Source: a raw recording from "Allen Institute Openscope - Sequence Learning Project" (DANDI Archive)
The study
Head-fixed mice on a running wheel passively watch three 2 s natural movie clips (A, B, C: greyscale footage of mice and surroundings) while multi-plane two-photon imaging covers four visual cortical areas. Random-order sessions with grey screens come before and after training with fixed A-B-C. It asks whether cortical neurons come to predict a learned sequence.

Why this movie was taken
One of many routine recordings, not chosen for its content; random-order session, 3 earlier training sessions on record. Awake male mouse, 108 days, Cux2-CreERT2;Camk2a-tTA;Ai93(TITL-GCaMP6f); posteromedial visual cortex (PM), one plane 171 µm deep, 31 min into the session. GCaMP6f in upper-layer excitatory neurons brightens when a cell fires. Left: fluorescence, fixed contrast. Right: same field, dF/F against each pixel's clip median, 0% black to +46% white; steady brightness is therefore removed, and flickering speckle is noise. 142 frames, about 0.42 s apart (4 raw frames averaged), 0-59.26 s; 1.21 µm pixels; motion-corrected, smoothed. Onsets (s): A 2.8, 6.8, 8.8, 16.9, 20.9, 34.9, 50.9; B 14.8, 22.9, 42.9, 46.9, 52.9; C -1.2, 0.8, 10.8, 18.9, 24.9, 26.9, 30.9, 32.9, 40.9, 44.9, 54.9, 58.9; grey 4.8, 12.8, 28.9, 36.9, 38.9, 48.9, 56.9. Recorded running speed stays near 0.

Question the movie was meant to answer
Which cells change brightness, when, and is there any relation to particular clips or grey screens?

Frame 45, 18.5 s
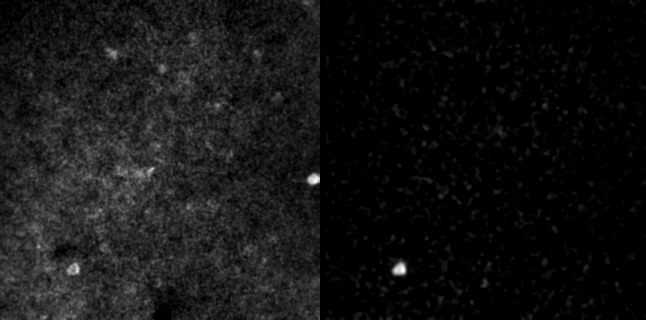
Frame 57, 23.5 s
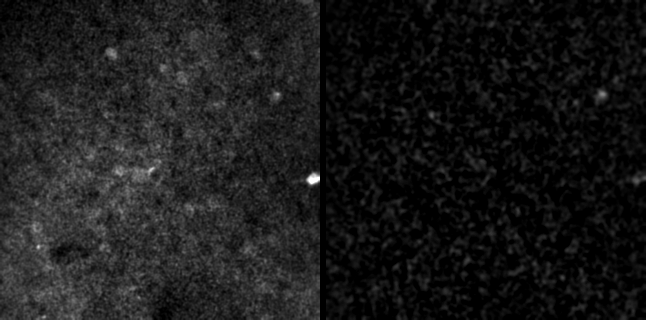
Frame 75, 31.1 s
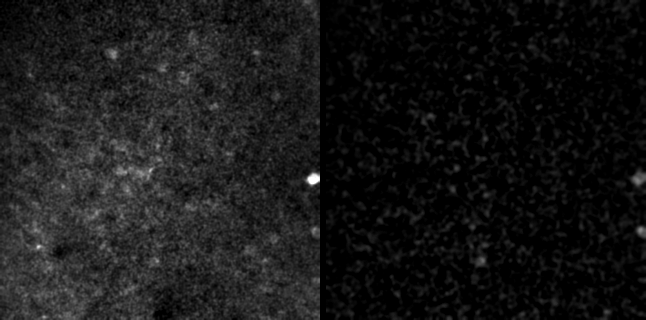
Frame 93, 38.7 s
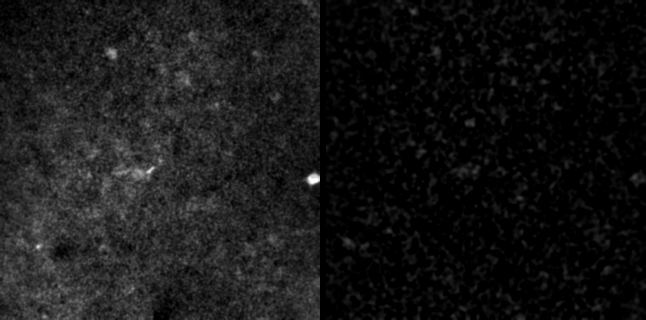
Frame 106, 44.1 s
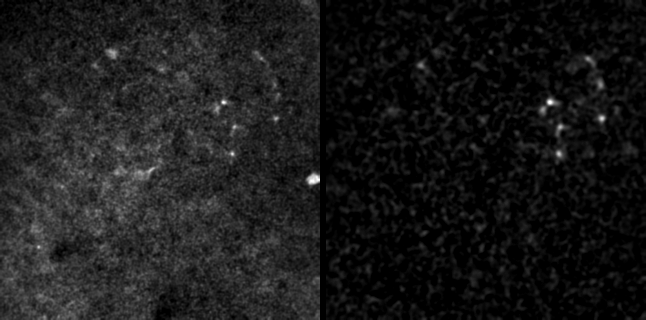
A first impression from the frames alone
The late-B branch lies close to the arbor of a C-preferring soma that stays quiet: possible local dendritic event. Seen: at 16.8 and 48.8 s a branching patch lights up beside the soma with thin processes while that soma shows no comparable rise. At 55.5 s the same soma fires very strongly and its dendrites extend into roughly the same territory. The notes linked the branch in time to the distant corner soma but did not consider this neighbour as its owner. If the branch belongs to this soma, clip B drives a dendrite without its cell body, a local event. A dendrite of another, out-of-plane neuron crossing the same place is at least as likely. The overlap is judged by eye.

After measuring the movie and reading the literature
Late-clip-B branches point to a different cell
Fine branches that light up at the end of clip B in all ten showings on two recording days, and weakly on a third, do not behave like part of the neighbouring cell whose body stays quiet; they are more likely processes of another neuron that the imaging plane misses.

A fine branching structure near the upper left of this PM field brightens briefly at the end of clip B. The first reader saw it twice beside a quiet soma and asked whether it might be that cell's dendrite firing alone. Who owns it cannot be shown without a z-stack or tracing; what follows is the evidence available from one plane in one mouse.

The structure is real and regular. It lights in 5 of 5 B showings, 1.7-2.0 s after onset, and in 0 of 24 A, C or grey windows; a pattern learned from four events recognises the fifth (r 0.55-0.74, other frames at most 0.22). The same branch appears in 5 of 5 B showings on day 109 and in 0 of 25 other windows. On day 102 it is weak but still B-selective (p=3e-5). Four-frame averaging and smoothing blur its timing to about 0.4 s and its outline by a few micrometres, but would not create a clip-specific shape on separate days. Motion regression showed no consistent shift.

The proposed owner is not supported. In all 27 frames where the neighbouring soma fires strongly, over three sessions, the late-B pixels stay between -8 and 12 units. In 11 of those frames the soma's own processes are clearly lit, up to 134. Conversely, the soma is near baseline at 9 of 10 strong branch events; the tenth has a modest rise. The orientation of the processes points to a centre about 35 µm away, whereas the same test on the soma's own arbor correctly finds the soma. A diffuse patch at that centre fades more slowly than the thin branches in 10 of 10 events, as the blurred body or trunk of an out-of-plane neuron would.

Some results are less tidy. On day 109 the estimated centre falls about 25 pixels lower. Pooled overlap of the two arbors is 77 pixels against 49 expected, though within the shift null. In the main movie the soma tends to follow the branch by two frames (r=0.25), which the other two movies do not show. Some layer 2/3 branches show no calcium from back-propagating spikes (PMC8979587), so darkness during firing is not proof alone. An axonal arbor, or a local event in an unseen neuron, remains possible.

A corner soma about 270 µm away shares the timing but varies independently in size. Brief responses to one moment of a natural clip are known in V1 (PMC8397750); this adds one instance in PM. The cause of the late-B response was not tested; it occurs whatever clip follows, so nothing here shows prediction. The useful outcome is a correction: adjacency suggested a local dendritic event, while timing and anatomy favour a different neuron.

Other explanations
1. Local dendritic event in the named soma's own branch (the reader's reading), about 0.05. For: proximity, crossing processes, soma quiet, known branches lacking back-propagated calcium. Against: orientation points elsewhere, branch dark in 27/27 firing frames.
2. Local dendritic event in a different, unseen neuron, about 0.05-0.1. Cannot be excluded, as that soma is not resolved. Against: branches and diffuse patch rise together.
3. Part of the corner soma at (4,311), about 0.02. For: same late-B timing (branch-corner r 0.78, 0.73, 0.50). Against: over 200 px (about 270 µm) away; amplitudes dissociate (day 109 corner 64 and 138 against 349 and 357, branch 54-69).
4. Axonal arbor of another neuron, about 0.1. Not separable at this resolution.
5. Motion, focus, averaging or display artefact, about 0.01. Against: clip-specific, same shape on separate days, no consistent shift.

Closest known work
Nearest, opened in passages: PMC8397750, mouse V1 neurons responding to repeated natural clips in brief episodes, precise in movie time across weeks with changing gain. Same: brief, time-locked response on several days, with day-to-day size differences. Left as new: one instance in PM, seen in fine processes.
PMC8979587 (opened): L2/3 branches where back-propagating spikes evoke no calcium; supports rival 1 in principle.
PMC6974354 (opened): V1 layer 5 compartments strongly coupled; most compartment-specific events are proximal. Different layer and area.
PMC10192216 (opened): OpenScope somata and apical dendrites over days, same Cux2 line; different stimuli; no such case in the passages read.
PMC10619982 (movie-fields), PMC6821494 (most dendritic transients are global), PMC10849505 (V1 sequence learning): abstracts only, not opened.

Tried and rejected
Named soma as owner (overlap, lagged correlation, branch during firing, orientation centre). My first pooled soma-firing set excluded frames with a bright branch, a circular choice; repeated without it, all 27 frames stayed and the result held. Corner soma as owner. Motion or focus. The reader's event list: 24.8, 44.6 and 54.6 s were missed. Prediction of the next clip: no evidence. C preference of the named soma: largest responses are early in C on days 108 and 109, but it also fires in A; not seen on day 102.

